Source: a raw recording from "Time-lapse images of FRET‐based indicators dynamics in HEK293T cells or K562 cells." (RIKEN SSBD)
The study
Tests FRET indicators for binding between cells of clustered protocadherins, adhesion proteins involved in neuronal self-recognition. Original and optimized linkers, and matched and mismatched pairs, are compared.

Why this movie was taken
It is one of several recordings of the matched chimera pair with optimized linkers. Two separately transfected live human HEK293T populations were mixed and imaged 24 h later (Olympus FV1000 confocal, 60x, one plane). Both express mouse γB2 with EC2-EC3 from γA3, lacking the intracellular domain; one carries the donor mTurquoise2 in EC1, the other the acceptor Venus in EC5. Both panels show the same 27.6 x 7.2 µm field (0.046 µm per pixel after 3x enlargement). Top, cyan: donor, 405 nm excitation. Bottom, yellow: acceptor excited directly at 515 nm, not a FRET channel. 60 frames, about 1.04 s apart, 0 to 61.2 s. Between frames 10 (9.4 s) and 11 (10.5 s), a brief 515 nm pulse was aimed at a 2.8 µm circle (not drawn), about 34% from the left and 42% from the top of each panel. Lightly smoothed; fixed contrast per channel; no drift or fading correction.

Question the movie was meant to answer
Does donor brightness in the targeted spot change after the pulse, as a test for FRET at this contact?

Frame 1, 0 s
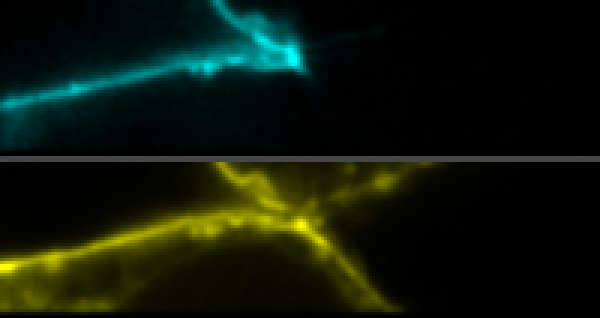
Two populations of HEK293T cells are holding on to each other through clustered protocadherins. From structural work, the first four extracellular domains of these proteins pair antiparallel across the gap, EC1 with EC4 and EC2 with EC3, while membrane-proximal domains form cis dimers, so trans and cis binding together can build a zipper-like lattice. EC2-EC3 carry much of the specificity; here both cells carry the same γA3 pair, so they should match. Removing the intracellular domain generally improves surface delivery. Antiparallel binding should bring mTurquoise2 in one cell's EC1 near Venus in the partner's EC5, allowing FRET. Bleaching Venus would then brighten the donor.

The contact is already mature: donor and Venus concentrate along the same long border and along a second one meeting it at a corner. The donor cell probably tapers between two Venus-expressing regions, since only Venus continues strongly along the membranes beyond the corner; a faint donor-bearing process, perhaps a filopodium, extends past it. Small knobs at the target carry both labels, possibly membrane folds or internalised complexes. Venus inside the lower cell is probably in secretory or endocytic membranes. Overlap shows co-enrichment, consistent with trans binding, but cannot establish nanometre proximity. No bleaching pulse has yet been delivered.

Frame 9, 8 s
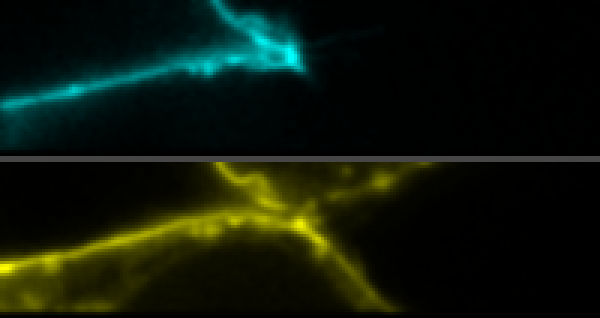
The contact holds steady over these 8 s. mTurquoise2 and Venus stay enriched along both borders and at their corner. Donor brightness at the target varies by only about 1%, while Venus dims by about 4% all along the contact, as expected from slow bleaching by the imaging light. The paired knobs at the target keep their places. They are therefore not quickly moving vesicles on this timescale; membrane folds or tethered complexes fit better, though slow-moving internalised material remains possible.

Small movements continue around this stable border. The wavy membrane above the corner shifts slightly, and Venus-bearing spots and internal membranes in the acceptor cells rearrange subtly, probably through actin-driven membrane motion and ordinary trafficking, or by moving slightly through the focal plane.

Steady brightness does not show that individual protocadherins are immobile, because molecules could exchange while the total stays constant. It does give a usable pre-bleach baseline: a sudden, local donor rise of more than a few percent would stand out from this background. FRET is still untested.

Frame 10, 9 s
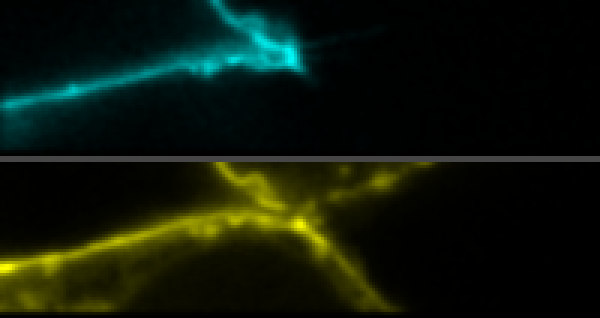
The contact did not visibly change over this last second before the pulse. mTurquoise2 and Venus still share both borders and the corner, the paired knobs at the target remain in place, and the wavy membrane above the corner keeps its folds with only slight shifts, no larger than those between earlier frames. The adhesion is therefore at a near-steady state on this timescale, although individual protocadherins may still be exchanging within it.

This is the final pre-bleach state, so it is the closest reference for the test. Donor and acceptor are both abundant at the target, which means a missing donor response could not be blamed simply on one partner being absent. It could still reflect too few correctly paired molecules, unfavourable fluorophore distance or orientation, or incomplete Venus bleaching. Whether the matched EC2-EC3 domains bring the labels within FRET range remains untested.

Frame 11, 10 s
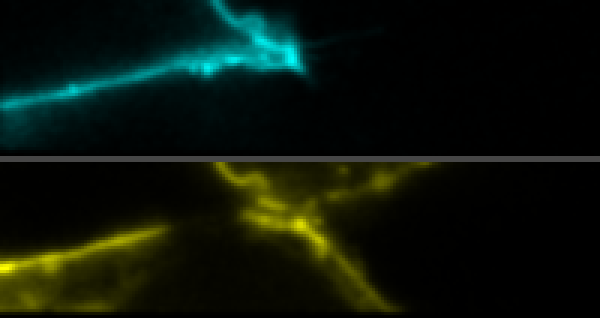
The pulse has destroyed Venus fluorescence along about 3 µm of the contact, while the adhesion itself remains in place. Venus at the target falls by almost 90%, including in the knobs, but mTurquoise2 still traces an unbroken membrane there, so the cells have not separated. Venus stays bright on the border to either side, though the stretch toward the corner dims by about 15%, probably from the fringe of the pulse. Little unbleached Venus has entered the gap within about a second, but ordinary membrane diffusion would also refill little of it this quickly.

At the same place, mTurquoise2 brightens by about 14%, more than ten times its pre-pulse variation, at the knobs and along the border between them, without a similar rise at the corner or distant border. This is the direction expected if donors had been passing energy to Venus in the partner cell, and so supports FRET between matched EC2-EC3 pairs. Venus photoconversion looks a weak alternative, because a nearby patch of bleached membrane with little donor gained almost no donor signal. Direct activation of the donor by the pulse is another possibility: illumination at the acceptor's wavelength brightens some other cyan proteins by 10-15% [PMC3072413]. A contact with mismatched partners is the proper test.

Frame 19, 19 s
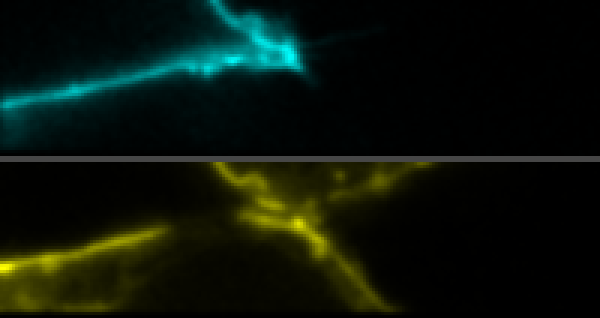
Venus at the cell surface hardly moves along this contact, while Venus inside the lower cell mixes quickly. Nine seconds after the pulse, the bleached border is still almost empty and neither edge of the gap has moved or blurred measurably. A freely diffusing membrane protein (often about 0.1 µm²/s or more) would have blurred these edges by roughly a micrometre. The surface molecules are therefore held or strongly slowed. Trans binding or a cis/trans lattice could do this, but so could crowding, and the movie does not report which. Bleaching above and below the imaged plane would slow refilling too.

A faint haze has risen across the target, from about 11% to 16% of the earlier Venus level. Most of this rise lies 0.5-0.8 µm inside the lower cell rather than at the border. It probably comes from bleached internal membranes, such as the endoplasmic reticulum, exchanging with unbleached ones.

mTurquoise2 still marks a continuous border, and at the target it remains about 11% above its pre-pulse level. Most of the donor rise thus persists while its acceptors remain dark, as expected from lost FRET.

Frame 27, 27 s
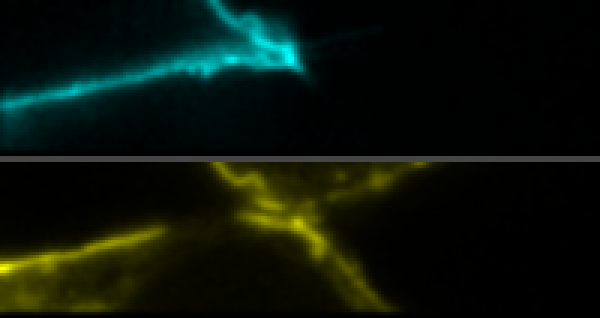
Surface Venus still holds its place, and the contact changes little over these 8 s. Seventeen seconds after the pulse, Venus has not refilled the bleached border: only the faint internal haze crosses it, no stronger than before, and both edges stay as sharp as they were. At 0.1 µm²/s, free diffusion would by now have spread Venus about 1.8 µm from each side, enough to cloud the whole gap. The edges have blurred by less than 0.1 µm, so the effective diffusion is probably below about 0.003 µm²/s. No substantial delivery of fresh Venus by trafficking is visible.

This stillness need not come from matched trans binding. In two mismatched contacts from the same study, where the EC2-EC3 domains should not pair, bleached gaps stay just as sharp and empty. Cis assembly, crowding at the contact or generally slow motion of these large proteins could be the brake.

mTurquoise2 stays continuous through the gap and remains about 9% above its pre-pulse level, slightly lower than before. That is what lost FRET predicts while acceptors stay dark, whether donors keep the same partners or exchange onto other darkened ones. The knobs change shape slightly but stay attached to the border, which fits membrane folds better than free vesicles.

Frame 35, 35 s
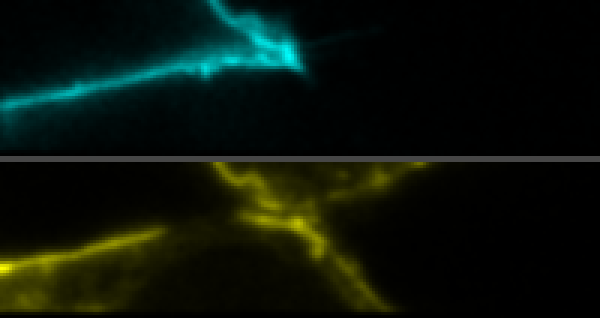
The contact is still holding its bleached Venus in place, but part of the donor gain is being lost. Twenty-five seconds after the pulse, the border in the gap remains almost empty and its edges have still blurred by less than 0.1 µm. The acceptors' effective diffusion is therefore probably below about 0.002 µm²/s, far slower than a typical free membrane protein. What holds them cannot be read from this contact alone.

mTurquoise2 remains continuous through the gap, but at the target it has slipped from about 9% to 5-6% above its pre-pulse level, while the distant border stays nearly constant. Returning FRET is an unlikely cause, because unbleached Venus has not come back to the membrane. The membrane itself is reshaping: one of the two knobs is flattening toward the border and the other is narrowing. Local movement, or donor-bearing membrane leaving the focal plane, is therefore the likelier explanation, though faster fading of unquenched donors could contribute.

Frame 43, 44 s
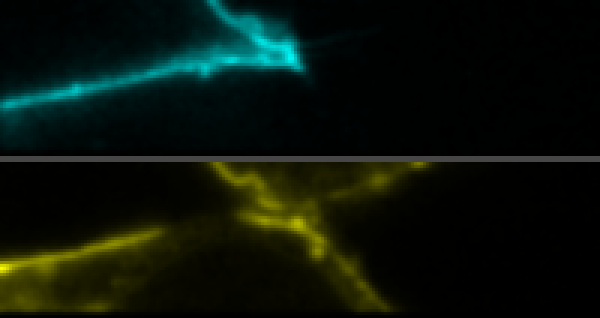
The contact keeps its bleached Venus in place, while the knobs at the target change shape. Thirty-four seconds after the pulse, the gap still holds only haze, and the bright Venus on either side ends within 0.1 µm of where it did just after the pulse. Effective diffusion is probably below about 0.0015 µm²/s. Because these proteins lack the intracellular domain, anchoring to the cytoskeleton through that tail cannot be the brake. A related protocadherin, γB4, builds an ordered array between cells when its intracellular domain is removed [PMC11830823], so ordered assembly is possible here, but this movie cannot show it.

Of the two knobs, one has now flattened into the border, leaving a single peg that points into the lower cell and stays attached. mTurquoise2 at the target is only about 4% above its pre-pulse level, continuing its slow decline. This reshaping probably accounts for part of the loss.

Meanwhile, Venus-bearing internal membranes in the lower cell rearrange within seconds, probably through ordinary trafficking, so the cell is active. No visible delivery from this pool refills the surface gap.

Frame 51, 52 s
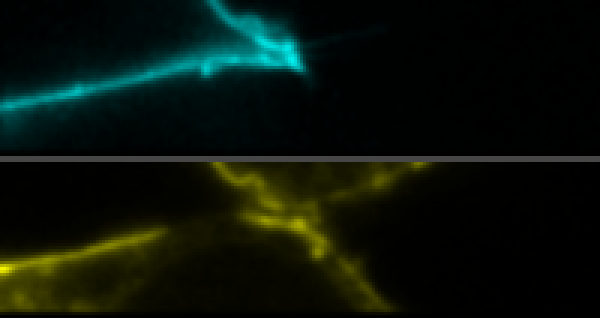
The contact still keeps bleached Venus in place about 42 s after the pulse, but the donor has now returned to its pre-pulse brightness. Only haze crosses the gap, and Venus on both sides still stops within about 0.1-0.15 µm of the original edges, with no measurable blurring. Effective diffusion is thus probably about 0.001 µm²/s or less.

mTurquoise2 at the target falls over this interval from about 4% above its pre-pulse level to that level itself. The distant border is 2-5% below its own starting level, so only a small local excess remains. Since acceptors at the membrane are still dark, re-quenching does not explain the loss. Reshaping or slight movement of the membrane through the focal plane is likelier, and faster fading of unquenched donors is possible.

The single donor-bearing peg at the target stays attached to the border, favouring a small fold or protrusion over a released vesicle. Its continued reshaping makes late local brightness a poor guide to FRET.

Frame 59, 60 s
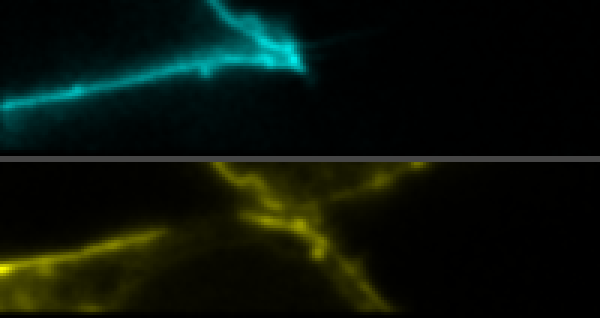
The bleached Venus stays in place 50 s after the pulse, while the donor at the target keeps slipping. The bright Venus on either side still ends almost where it did. The haze crossing the gap peaks 0.5-0.8 µm inside the lower cell and continues into a dim rim around a dark, rounded region, probably its nucleus. Much of it therefore comes from internal membranes rather than from Venus returning to the surface.

mTurquoise2 remains continuous through the gap, and the peg stays attached but dims. Donor brightness at the target ends this interval about 4% below its pre-pulse level, much like the rest of the border, so the local gain that followed the pulse has gone. This late loss does not argue for renewed FRET, because surface Venus has not returned. It does mean that only the first 20 s or so after the pulse, before the knobs reshaped, give a clean reading of the donor response.

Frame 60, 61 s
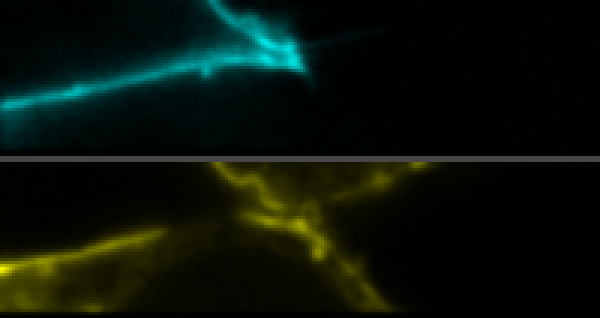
The contact did not visibly change over this last second, and the bleached border ends the recording still unfilled, 51 s after the pulse. mTurquoise2 runs unbroken across the gap, with its peg attached, so the cells remain joined while the local acceptors stay dark.

An unfilled gap shows that Venus hardly mixes along the border, but individual trans bonds could still break and re-form with neighbours. It is not a sign of matching either, since mismatched contacts in the same study also fail to refill.

The answer to the movie's question is yes: the donor at the target rose by about 14% just after the pulse, then lost this gain gradually, and it is now slightly below its starting level. The prompt rise fits lost FRET between matched EC2-EC3 pairs. Venus photoconversion or direct activation of the donor should also occur at mismatched contacts, yet the two examined showed at most a 3% rise after losing as much Venus. The slow decline is not explained by returning acceptors, and probably reflects membrane reshaping, with donor fading possible.

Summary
Two HEK293T populations hold together through clustered protocadherins carrying the same γA3 EC2-EC3 pair. In other structural work, EC1-EC4 bind antiparallel between cells, and cis dimers can link these bonds into a lattice [PMC8901172]. This should bring mTurquoise2 in EC1 close to Venus in the partner's EC5.

From 0 to 9 s, both labels were co-enriched along two borders meeting at a corner; the donor was steady within about 1%, and Venus faded slowly under the imaging light. By 10 s the pulse had removed almost 90% of Venus from about 3 µm of border, yet mTurquoise2 still ran across the gap, so the cells stayed joined. The donor there rose by about 14%, as expected if it had been losing energy to Venus.

From 10 to 61 s the border did not refill, and the gap's edges did not blur; a faint haze came back within about 8 s, mainly inside the lower cell. Meanwhile one knob at the target flattened, the other narrowed into an attached peg, and the donor gain was gradually lost.

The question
Yes. Between 9 and 10 s, Venus vanished from the target and mTurquoise2 brightened by about 14%, without a similar rise at the corner or distant border. Three other matched contacts (two of this pair, one γB2 with γB2) rose by about 20%, while two mismatched contacts rose by 0-3% after a similar loss of Venus. The rise therefore depends on matched EC2-EC3, which favours FRET across the contact over Venus photoconversion or direct activation of the donor. The gain did not last: the donor was about 11% up at 19 s, 9% at 27 s, 4% at 44 s, back to its starting level by 52 s and about 4% below it at 60 s. Surface Venus stayed absent, so returning FRET is not the cause. Membrane reshaping or movement through the focal plane is likelier, and faster fading of unquenched donors is possible. Only a few contacts were compared, so more of each pair are needed for a firm efficiency.

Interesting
1. Surface Venus does not refill the gap over 51 s, and its edges blur by less than about 0.1 µm, which puts effective diffusion near or below 0.001 µm²/s. I am confident of the missing recovery. Matched trans binding is not required for it, because gaps at two mismatched contacts stayed equally sharp. Cis assembly, crowding or generally slow motion may be responsible. Bleaching unpaired membrane, at a known temperature, and cis-interface mutants would test this.

2. Of two donor-bearing knobs reaching into the lower cell, one flattens into the border by about 44 s and the other narrows into a peg. Bound membranes may be folding into the Venus cell, perhaps as an early step toward internalisation. I am fairly sure of the reshaping, but the interpretation is speculative and no release was seen. Similar pegs stud one mismatched contact, on the donor cell's side, so they need not depend on matching. Longer z-stacks with a membrane dye and dynamin inhibition would help.

3. Beyond the corner, the Venus border with little visible donor dims by about a third, no more than the paired border does, so imaging fade explains that. Its patchiness nearly doubles by about 44 s, however. Protocadherin may be clustering or the membrane moving; my confidence is low, because a focus shift could do the same. Z-stacks with a second membrane marker, at lower laser dose, would test this.

